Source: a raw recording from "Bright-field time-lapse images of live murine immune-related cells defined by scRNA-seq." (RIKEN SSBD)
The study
The depositors filmed single live mouse cells in bright field, then isolated them with an automated cell picker and profiled them by single-cell RNA sequencing, which gave each cell its type. One set covers three cell lines (T cell, leukemia, hematopoietic progenitor), the other primary blood CD4+ T, CD8+ T and B cells.

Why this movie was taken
It is one of many recordings linking a cell's appearance over time to its sequenced type. This cell was assigned to the leukemia line; the three lines were apparently imaged as a mixture (inferred from the file name). Single panel, greyscale transmitted light, one focal plane, 20x objective, no fluorescent marker; brightness is optical contrast and depends on focus. 30 frames, 1 min apart, 0 to 29 min. The field is a 32 x 32 µm crop, enlarged 4x to 0.08 µm per pixel, with fixed contrast and no frames dropped or averaged. The crop appears re-centred on the cell in each frame (inferred), so travel across the dish cannot be read. No treatment or control is recorded; medium, temperature and substrate are unknown. The recording was not chosen for any event.

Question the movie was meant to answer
What do the outline, surface and internal texture of this cell look like over 29 min, and do they change?

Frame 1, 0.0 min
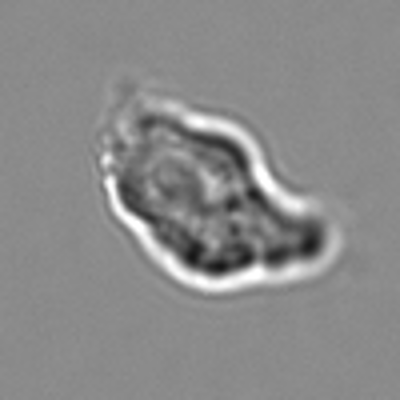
This is a single living mouse leukemia cell, assigned to that line by its later RNA profile. A blood-lineage cell like this carries a large nucleus in a thin shell of cytoplasm, bounded by a membrane over a contractile actin-myosin cortex. In other motile leukocytes, actin polymerisation pushes out a thin front while myosin squeezes the rear into a tail, or uropod; when that asymmetry is lost, cortical tension rounds the cell up. With no recorded stimulus, the movie asks how stable this cell's outline, surface and contents are over 29 minutes.

At the start the cell is polarised rather than round, about 20 µm long and 10 µm wide. One end spreads into a faint, ragged fringe, so thin that it barely refracts light, probably a ruffling lamellipodium. The opposite end narrows into a thick, smooth knob resembling a uropod. A front-rear axis is therefore likely, though one frame cannot show which way the cell moves. The broad half holds a rounded body roughly 4 µm across, perhaps a nucleolus or part of the nucleus; a vacuole is also possible. Dark granules, possibly mitochondria or vesicles, crowd toward the knob, as organelles often do behind a leukocyte's nucleus. The largely continuous, sharp border and structured interior suggest an intact cell, with no obvious blebbing.

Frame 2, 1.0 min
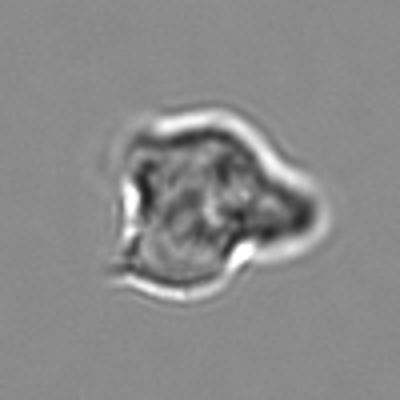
The cell is actively remodelling its cortex: within one minute it has shortened from roughly 20 to 17 µm and broadened toward 15 µm, yet it keeps the same front-rear axis. The broad end has lost its ragged fringe along the middle, where the border is now steep and slightly hollowed. Thin material persists at its two corners, as a faint veil at one and a short spike at the other. Actin protrusion has probably stalled or been pulled back centrally while continuing at the corners, as when a leukocyte front splits, though ruffles folding upward could look similar.

The knob persists, and a sharp cleft now separates it from the body on one side, consistent with local actomyosin contraction or with the adjacent flank bulging out. That flank has lost its dark granules and looks smooth, so the contents have probably shifted with the shape change. The rounded body is no longer distinct; it may have turned, deformed or left focus, so its identity stays open.

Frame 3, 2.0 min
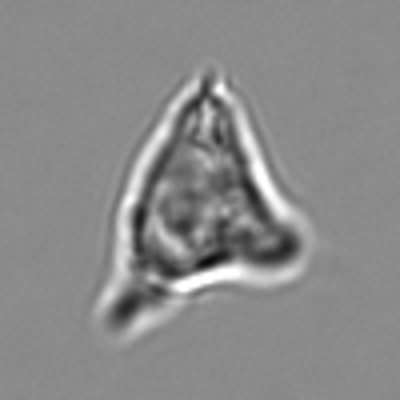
The cell has given up its single front and pulled into three poles, stretching from about 17 to 23 µm tip to tip within a minute. Against the stationary background it has also moved about 5.5 µm toward its former ragged end. The two corners where thin material persisted have most likely grown apart: the veiled one into a tapering point, the spiked one into a blunt arm about 5 µm long, each reaching about 5-6 µm beyond the earlier outline. This supports the front splitting suggested earlier, with two actin-driven protrusions competing. The arm is darker and thicker than a thin sheet, so cytoplasm has probably flowed into it. Lines converging near the pointed tip could be membrane folds or cytoskeletal bundles.

The knob persists, now rounder and still dark, and its tip has been drawn in by about 6 µm in the direction of travel, as expected of a uropod-like rear. The bulging flank has drawn in, and the sharp cleft has opened into a long, shallow hollow between knob and arm. Such taut edges suggest cortical tension between pulling or anchored poles, though adhesion is not visible. A bright crescent beside a rounded central region may mark the nuclear edge.

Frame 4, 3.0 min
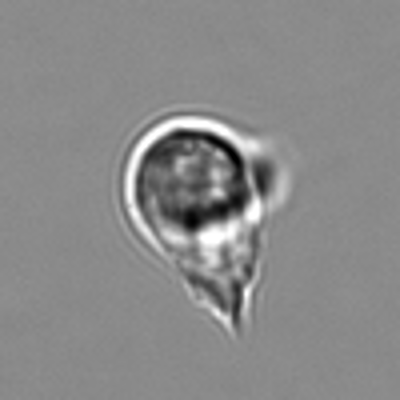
The cell has abandoned its three poles and lurched about 9 µm against the stationary background, the largest move so far, pulling most of its volume into a tight ball about 9 µm across. The ball now sits where the base of the blunt arm was, so cytoplasm has probably been drawn toward that protrusion as the other two poles were withdrawn. Its smooth, strongly refracting border fits a thicker, rounder body under higher cortical tension, probably from actomyosin contraction. The ball probably holds the nucleus, though its edge cannot be separated from the mottled contents.

One tapering extension, roughly 9 µm long, leaves the ball on the side toward which the cell moved. It reaches well beyond the previous three-poled outline, so it is more likely a new protrusion than a tail left behind. A sharp dark-bright boundary where it begins suggests a steep drop in thickness to a flatter region, and its converging ridges look like membrane folds gathered toward the tip. A small out-of-focus lump on the ball's flank lies on the side where the knob was and could be what remains of it, or a bleb. Poles can change more than once within a minute, so these matches are probable rather than certain.

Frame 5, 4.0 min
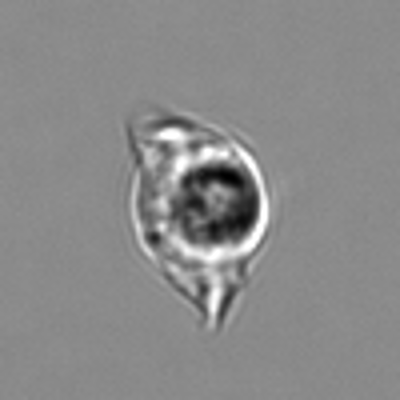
The cell has partly reversed its rounding, spreading a flatter skirt of cytoplasm around a compact thick core, and has moved little (under 2 µm) while doing so. The core now measures about 7 µm, against 9 µm for the ball a minute ago, and the skirt surrounds most of it, widest on one flank and at the end opposite the taper. There it rises to a new pointed corner with a curved ridge, probably a membrane fold or an actin-driven ruffle. The corner lies beyond the previous outline, so it is newly spread cytoplasm. Renewed protrusion with relaxing cortical tension would explain this, although tilting or a focus shift could also expose part of a skirt hidden before.

The core is most likely the nucleus-containing region, but the nuclear edge remains unresolved. A dark granule about 1 µm across lies in the thin flank, perhaps a vesicle.

The tapering extension persists, with straight ridges still converging at its tip. The tip has drawn back about 2 µm, so this young protrusion seems to have stalled while the cell begins to spread at the opposite end. The small lump on the ball's flank is gone, whether resorbed or turned out of view.

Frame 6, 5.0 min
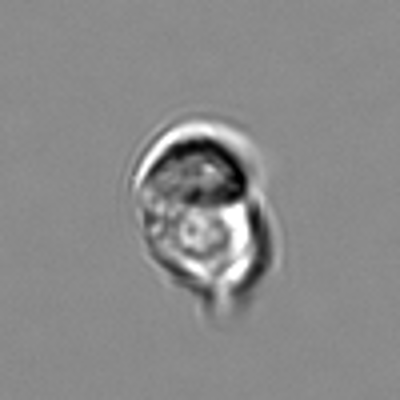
The cell is pulling itself together again. It has drawn in the skirt's pointed corner and curved fold and replaced them with a smooth, steep dome at the end opposite the taper. Tip to tip it has shortened from about 19 to 17 µm, while its width stays near 11 µm. Cortical contraction has probably withdrawn the thin edge and pushed cytoplasm into the dome, so the spreading seen a minute ago was brief. The taper has dwindled to a blurred stub roughly 3 µm long. Its tip lies within about 3 µm of its earlier place on the dish while the flat half of the body has extended toward it, so the cell has largely flowed into the extension instead of pulling it in.

Between dome and stub, a pale rounded body about 4 µm across is now visible, with a dark spot inside. It resembles the body seen at the start and could be a vacuole or part of the nucleus with a nucleolus. Because the dark core has changed from a disc to a cap beneath the dome, its darkness may mark thickness rather than the nucleus, so my earlier nuclear assignment is less secure.

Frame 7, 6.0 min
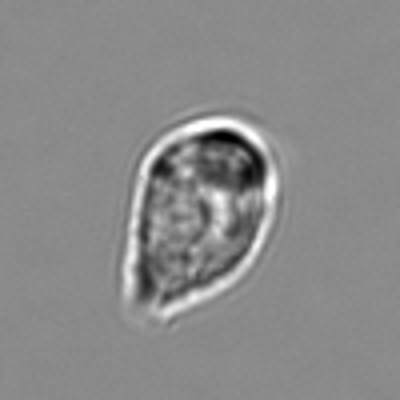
The cell has merged its dome and flatter rear into one smooth teardrop, about 17-18 µm long and 11 µm wide, without moving appreciably. The step between the two regions has softened and the dark cap has shrunk to patches beneath the blunt end. Cytoplasm has therefore probably flowed back from the dome, evening out thickness under a continuous, tense cortex. The border of the tapering half has also reversed from dark-outside to bright-outside, so a lifted edge or focus shift could account for part of this.

The taper now ends at one corner, with one straight flank leading to a blurred, blunt tip. That tip lies about 6 µm to the side of where the stub ended a minute ago and outside the earlier outline. The cell is therefore not simply held by one fixed anchor; it has probably pushed out a new corner or swung its pointed end sideways.

The pale body with its dark spot has faded into mottled contents, but a curved dark edge beside a bright band persists near its former position. That edge could belong to the nucleus; a simple, sharply bounded vacuole now seems less likely.

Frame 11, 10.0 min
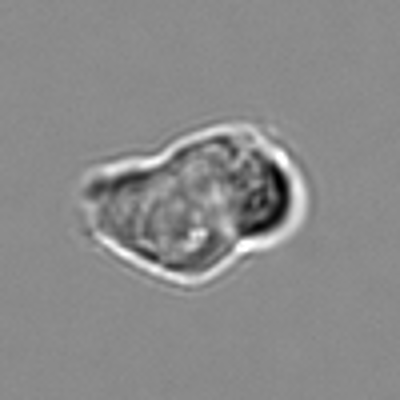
The cell has shuttled across the dish and back, using the same smooth pole as its rear. By 7 min it had pulled into a smooth ball about 11 µm across, with only ragged tags at nearly opposite poles. The tag where the taper had been was about 3 µm long, and its tip had been drawn in by some 5 µm as the cell moved 4-5 µm away from it, so this taper did retract. High cortical tension from actomyosin would produce the rounding.

By 8 min the cell had travelled a further 8 µm in the same direction. The second tag led as a ragged stub, and a steep, smooth bulge trailed where the retracted taper had been. Over the next two minutes the bulge kept its place on the dish within about 4 µm while the ragged part swung round it. From 9 to 10 min the cell then stretched about 6 µm back the other way and lengthened to about 18 µm. The bulge is now a trailing lobe about 6 µm across, set off by a notch, and the flatter, folded half leads. The change of axis is therefore mostly a pivot of the front around a rear that may be adhering.

This supports the first reading, thin ragged edges as fronts and smooth thick poles as rears, although the cell commits to no direction.

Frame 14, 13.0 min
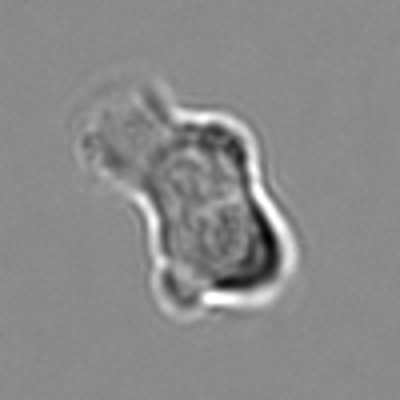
The cell has rounded in place and then sent its front out in a new direction from the same rear. It moved less than 1 µm per minute from 10 to 12 min. The smooth lobe persisted at 11 min as the cell bent into a bean with a ragged, folded pole opposite. By 12 min the cell was a compact body about 12-13 µm across, the lobe was reduced to a short taper in the same place, and a small beaded knob lay opposite. Cortical contraction probably drove this gathering.

Within the next minute the cell stretched to about 21 µm, its centre moved about 6 µm, and it spread a thin veil roughly 8 µm wide, with a faint curved edge, on the leading side. Its low contrast and ragged margin suggest a flat, actin-driven lamellipodium, though defocus contributes. The opposite end is thick and steep-sided and lies within about 3 µm of the earlier lobe, so it is probably the same rear, still held while the front turns. A side knob about 3-4 µm wide there is perhaps a bleb. A gentle waist between front and rear fits contractile squeezing.

The mottled core still shows no certain nuclear border.

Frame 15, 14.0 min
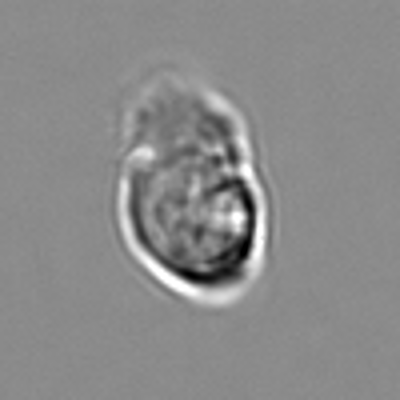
The cell has kept its polarity for another minute while tightening up, from about 21 to 19 µm long. The thin pole persists as a faint-edged cap roughly 6 µm long, now more in line with the body, so it was not just a momentary flicker of spreading. Against the stationary background its edge has swung to one side without reaching further out. Actin probably still supports it, but the front is steering or being trimmed on one side and is not yet gaining ground.

The thick end has rounded into a smooth dome about 12 µm wide, still close to its previous place, and the side knob has disappeared. Cortical contraction could have reabsorbed it, as blebs retract in other cells, but the cell may also have turned it out of view. The gentle waist has become a small fold on one flank and a slight indentation opposite, at the junction of thick and thin regions.

The dome holds a mottled, rounded area about 8 µm across, possibly the nucleus. A new dark ridge and bright patch beside it could be a membrane fold, a nuclear indentation or a vacuole.

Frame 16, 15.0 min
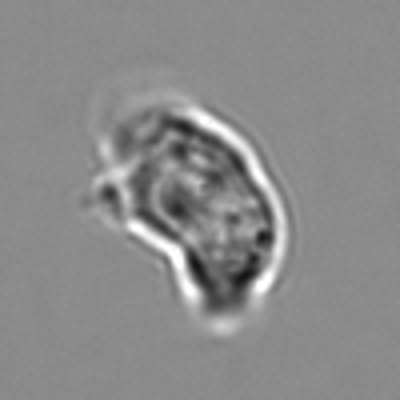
The cell has bent into an elbow and shifted its volume forward over a rear that has hardly moved. The smooth dome, about 12 µm wide, has narrowed into a blunt lobe roughly 6 µm wide within about 2 µm of the dome's place on the dish, while much of the thin pole has filled with thick, textured cytoplasm. One flank is now concave and the opposite one is a long, taut curve. Uneven cortical contraction has probably squeezed the contents out of the rear and into the front. The lobe is therefore best read as a contracting rear, still held in place; its blurred tip may have lifted out of focus.

The thin cap has shrunk to a ragged margin with a very faint outer arc, possibly residual lamella or only a defocus halo. Beside it, near the earlier flank fold, a small knob about 3 µm wide has appeared, perhaps gathered membrane or a bleb.

The ridge and bright patch are gone, which favours a transient fold over a stable vacuole. A pale curved edge around a dark spot could be the nuclear border with a nucleolus, but is not conclusive.

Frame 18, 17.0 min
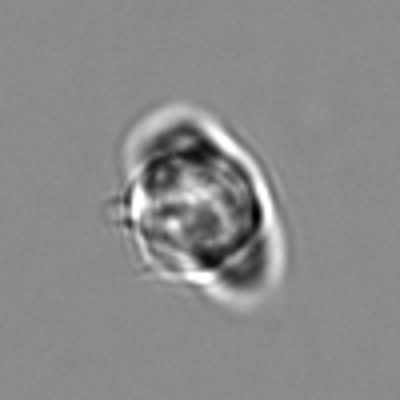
The cell has let go and set off: in two minutes it moved about 20 µm, roughly its own length, with the ragged pole on the leading side and the lobe beyond the former elbow trailing. The lobe's place on the dish, almost fixed until 15 min, jumped about 9 µm in the first of these minutes, so the rear has probably detached. In other leukocytes, Rho-dependent actomyosin contraction releases and retracts the uropod (PMC2808253, PMC3808352); here myosin is inferred.

The elbow's hollow filled in as the body caught up with its front. By 16 min the faint outer arc was gone and the small knob had become a beaded tag of parallel strands, and by 17 min a stub only about 2 µm long remained. The stub still lies ahead of the earlier tag on the dish, so the thin front was mainly overtaken by thicker cytoplasm.

At 17 min a sharply bounded core about 9-10 µm across has appeared, with a soft-edged lobe at each end. The new lobe is on the leading side and could be a pressure-filled protrusion, although tilt or height could also expose it. The core probably includes the nucleus, but its edge may simply mark greater thickness. The pale edge and dark spot seen at 15 min were not retained, weakening that nuclear reading.

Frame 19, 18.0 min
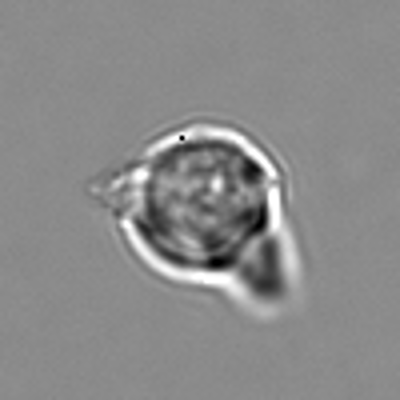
The cell has rounded its main body further while still moving forward, by about 4 µm. It has resorbed one of its two lobes, so most of its volume now sits in a nearly spherical core about 10 µm across. The folded flank beside the stub has smoothed into a continuous, sharply refracting border, as expected if cortical actomyosin tension rose and drew the lobe's cytoplasm back, although a tilt could also have hidden that lobe.

The other lobe persists at the trailing side, narrowed at its neck and about 5 µm long. Its position fits a contracting, uropod-like rear; its soft edge and lack of distinct granules could owe something to defocus. The core's dark rim runs across its base, suggesting that the bulky contents, probably including the nucleus, stay out of it.

On the leading side of the core, the stub has grown into a beaded, pointed wedge about 4 µm long that reaches well ahead of the stub's earlier place. Renewed actin-driven ruffling is therefore likelier than membrane merely gathered by contraction, so the ragged pole remains the front even while the body is compact.

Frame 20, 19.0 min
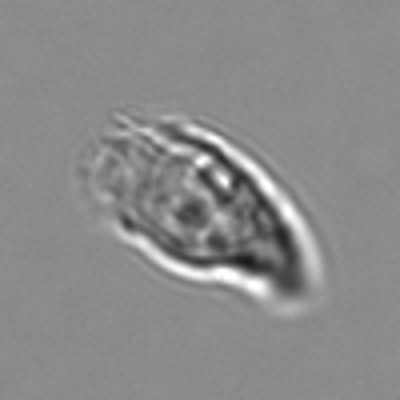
The cell has released its rounding and stretched from about 19 to 22 µm along the axis already set by the wedge and lobe, narrowing to about 10-12 µm. It did so almost entirely at the front: the leading edge gained about 2 µm while the rear tip kept its place on the dish, and the cell's centre moved under 2 µm. The pointed wedge has broadened into a thin, ragged pole with fine ridges and a faint curved margin, which favours renewed actin-driven ruffling over a rear that is again held, though flattening or tilting could also spread it.

The trailing lobe has lost its narrow neck and merged with the body into a smooth, blunt taper, leaving only a shallow hollow on one flank. Granular contents now reach closer to its base, so the tight core has probably been squeezed lengthwise.

Flattening also clarifies the interior: a dark spot about 2.5 µm across lies in a paler surround, with a smaller one nearby. They could be nucleoli, although no closed nuclear border is visible. The bright patch and dark bar by the flank resemble the transient fold at 14 min.

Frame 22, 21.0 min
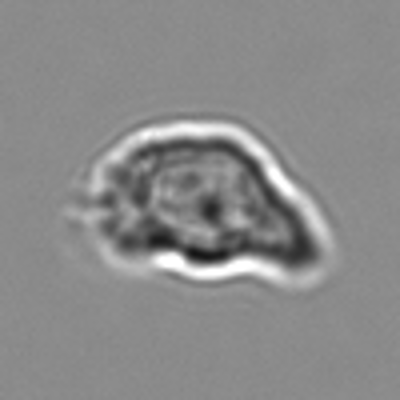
The cell has paused and then stepped forward again, keeping its thin pole in front and its taper behind. In the first minute it scarcely moved (under 1 µm) and shortened from about 22 to 19 µm, its hollow flank straightened, and a small beaded tag appeared beside the thin pole. By 21 min it had advanced about 5.5 µm, with the leading edge gaining about 6 µm, and was about 21 µm long. The front is now a blunt, granular end with faint strands 2-3 µm long, so the thin ruffle has probably been filled and overtaken by thicker cytoplasm while the pole itself moved on. The taper is more pronounced again and the flank beside it wavy, consistent with uneven cortical contraction as the rear is pulled along.

A rounded body about 8-9 µm across, with a nearly complete pale edge, stood out at 20 min and now appears as a less complete oval nearer mid-cell. It holds a dark spot and a fainter one, making it the strongest candidate yet for a nucleus with nucleoli. Dark granules now lie between it and the ragged end, probably organelles displaced by cytoplasmic flow. The bright patch and bar vanished within a minute, again favouring a transient fold.

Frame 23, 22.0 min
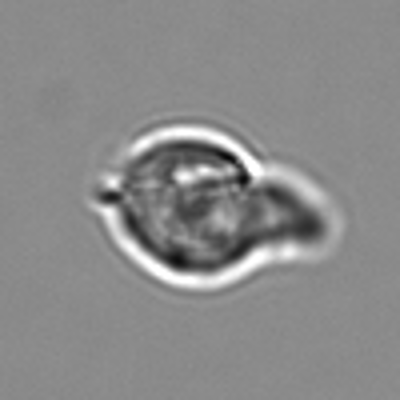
The cell has made a long step, about 9 µm in one minute, and compacted as it did so. Its blunt, granular front has filled out into a core about 11 µm across, while the trailing taper remains a distinct lobe roughly 6 µm long. Front and rear both advanced, by about 7 and 8 µm, so the cell rounded by bringing its body and rear up behind the front, not by pulling the front back. The wavy flank has become a smooth, strongly refracting curve, and the loose strands at the leading pole have been replaced by a compact knob about 2 µm wide. Rising actomyosin tension, gathering slack membrane into that knob, would explain this, although tilt could contribute.

The arrangement closely repeats that at 18 min, with the same smooth lobe trailing. A pole that stays behind the direction of travel while the opposite one ruffles and advances behaves as a uropod-like rear, although no uropod protein was stained.

A sharp notch now separates core from lobe on one flank. A bright band and dark bar run inward from near it, probably a cortical crease, supporting the recurring-fold interpretation. The pale-edged oval is no longer distinct, and its dark spot has given way to a diffuse patch; greater thickness may be obscuring the putative nucleus.

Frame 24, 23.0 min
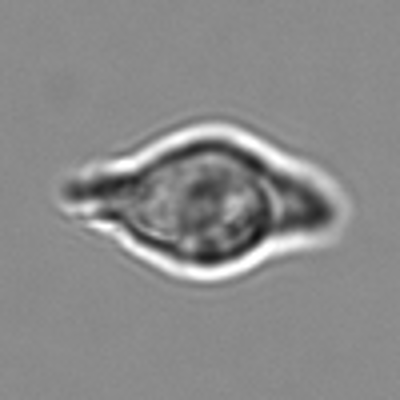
The cell has released its rounding and stretched again along the same axis, from about 19-20 to 22-23 µm, repeating the change between 18 and 19 min. Again only the front moved: the leading tip gained about 3 µm while the rear stayed within a fraction of a micrometre and the cell's centre moved about 1 µm. The compact knob has grown into a narrow process about 5 µm long, with two dark strands and a blurred tip. Unlike the thin, ruffled pole at 19 min, it looks thick and spike-like, so cytoplasm may have been squeezed into it, or actin may be pushing it out. Because its tip moved outward over a stationary rear, pulling against an anchored tip is unlikely.

The trailing lobe persists, but its sharp notch has opened into a straight slope, giving a spindle with two taut flanks. The bright band and dark bar vanished as the notch opened, supporting a crease made by contraction.

A crisp crescent now separates the body from the lobe, and a fainter pale line follows one flank near the new process. These could be parts of a nuclear envelope enclosing the dark central patch, but the crescent may equally be a thickness step or membrane fold.

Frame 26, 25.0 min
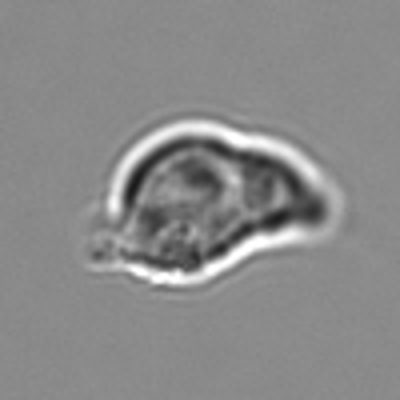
The cell has run forward about 15 µm in two minutes, its rear released and pulled along while the front changed form twice. By 24 min it had moved about 8 µm, passing over the place reached by the spike. A blurred leading end several micrometres wide, fitting renewed actin-driven ruffling, had replaced the spike, the trailing lobe had shrunk to a nub about 2-3 µm long, and mottled contents filled the body between. By 25 min, after another 7 µm, only a beaded knob about 2-3 µm wide remained at one corner of the front, and a smooth dome had bulged forward beside it. Cortical pressure may have pushed cytoplasm into that dome, as in bleb-like protrusion, though a turn of the cell could contribute. The lobe had widened again.

The tapered pole varies in volume but stays at the rear throughout the run, as a uropod-like pole would if its contents were squeezed forward and refilled.

The crisp crescent vanished at 24 min, and a broader pale band now marks the lobe's base. Its return with the lobe favours a fold or thickness step, although the nucleus lodging at the neck remains possible. Granules gather along the wavy flank near the knob, probably organelles displaced by flow.

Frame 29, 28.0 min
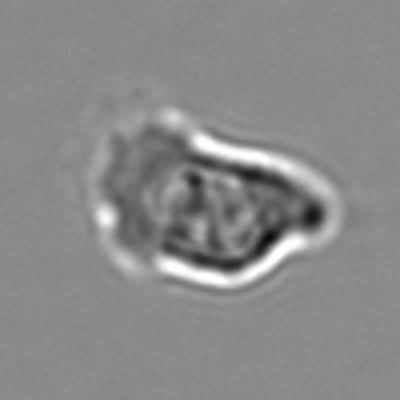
The cell has gone through another round of pause, step and spreading, still travelling with the taper behind. By 26 min it had moved only about 2 µm and drawn most of its volume into a ball about 10-11 µm across, set off from the trailing lobe by a neck, as rising actomyosin tension would do. It then moved about 9 µm by 27 min while still rounded, so a compact body can translocate, and the beaded knob shrank to a small peaked corner. A bright bar running about 5 µm inward from that corner at 26 min lasted only one frame, so it was probably a membrane crease.

Within the next minute the cell advanced a further 5 µm, lengthened from about 17 to 20 µm and spread a thin, ragged sheet about 6 µm deep and 13 µm wide at its leading side. Its low contrast and uneven margin favour an actin-driven lamellipodium, and its place ahead of the moving body marks it as the front. The lobe merged into a taper with a dark tip.

A very faint strand now lies behind the taper, clearest at 26 and 27 min. It is probably a retraction fibre or membrane tether, which migrating cells leave in their wake (PMC9786993), and suggests the rear adheres. Granules and folds still hide any definite nuclear border.

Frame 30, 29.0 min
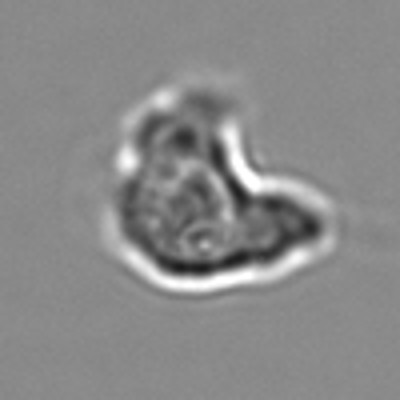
The cell has bent into an elbow as its front turned aside, while the tapered pole remained at the rear with its dark tip. Its centre moved about 3.5 µm, mostly toward the displaced front, and the rear followed by about 3 µm, so the cell is probably beginning a change of course. One flank has gone from nearly straight to a sharp hollow of roughly 90-100°, while the opposite flank is a long curve. The thin sheet has largely given way to mottled, thicker contents, leaving a blurred cap at the displaced end. Actin protrusion has probably shifted sideways, with cytoplasm flowing in behind it and cortical tension sharpening the hollow. The faint strand still trails from the taper.

The taper is now a lobe about 7 µm long with few granules. A pale arc curving along the hollow flank may be part of the nuclear border, with the nucleus kept out of the lobe. A ring about 3-4 µm across with a bright centre could be a vacuole or nucleolus.

Over 29 minutes the cell never held one outline for long. It kept reshaping without obvious loss of integrity, first while wandering with almost no net progress and then, after 15 min, while travelling some 65 µm behind a changing front with one lasting rear.

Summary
The cell behaves like a soft, motile leukocyte. Actin probably pushes out thin, ragged fronts, while myosin tightens the cortex, rounds the body and pulls in the rear. Neither protein was labelled, so this mechanism is inferred from shape and travel.

The frames are re-centred on the cell, but faint stationary background texture and specks show its movement over the dish. From 0 to 15 min it wandered: it covered about 56 µm of path but ended only about 5 µm from its start. It split its front into three poles at 2 min, lurched 9 µm into a ball with a new taper at 3 min, spread and regathered, and rounded at 7 min. From about 8 to 15 min a smooth, thick pole stayed within about 6 µm while ragged fronts swung out in different directions around it.

Between 15 and 16 min that rear let go. The cell then travelled about 66 µm net in 14 min, in steps of up to 10 µm per minute with pauses near 18-20, 22-23 and 25-26 min. The ragged pole led and the smooth taper trailed throughout. At 29 min the front swung sideways.

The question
The movie answers clearly that outline and surface change, and only partly what happens inside. The outline altered markedly, often within one minute: fringed and knobbed at 0 min, domed at 5, elbowed at 15, tapered at 21 and bent again at 29. Smooth, refracting borders coexisted with ragged sheets, strands and beaded knobs. Many of these changes accompany crawling: the front thins and spreads, then thicker cytoplasm overtakes it.

The internal texture stayed mottled and granular, but its pattern shifted. Rounded bodies appeared at 0, 5 and 29 min, and a pale-edged oval at 20-21 min. One focal plane cannot separate movement of contents from tilt, thickness or focus. The cell showed no obvious loss of integrity.

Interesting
1. A switch from wandering to directed travel. I am confident of the switch, assuming the dish stayed still; a round T cell in the same dataset mostly shifted only about 1 µm or less per minute against its own background. Release of a held rear at 15-16 min is a likely trigger, since in other leukocytes Rho-driven myosin contraction retracts the uropod (PMC3808352), but adhesion was not seen. Adhesion imaging and ROCK inhibition, with a wider field, could test this.

2. Inchworm-like steps behind a durable rear. At 18-19 and 22-23 min the front extended 2-3 µm while the rear stayed put; the longer steps moved front and rear together. The taper's role as the rear is well supported by travel and by a faint trailing strand at 26-29 min; other leukemia cells in the dataset trail clearer strands. Its identity as a uropod needs phospho-ERM or CD44 staining. A fixed rhythm is unproven: leukaemic lymphocytes elsewhere change between round and irregular forms in under 20 s (PMC3995717), so one frame per minute may miss cycles.

3. A possible nucleus excluded from the taper. The oval with dark spots at 20-21 min and the pale arc at 29 min suggest a deformable nucleus kept ahead of the taper, with granules moving around it. Confidence is low. A live DNA dye, with nucleolar and mitochondrial markers, would separate nucleus, vacuole and membrane fold.

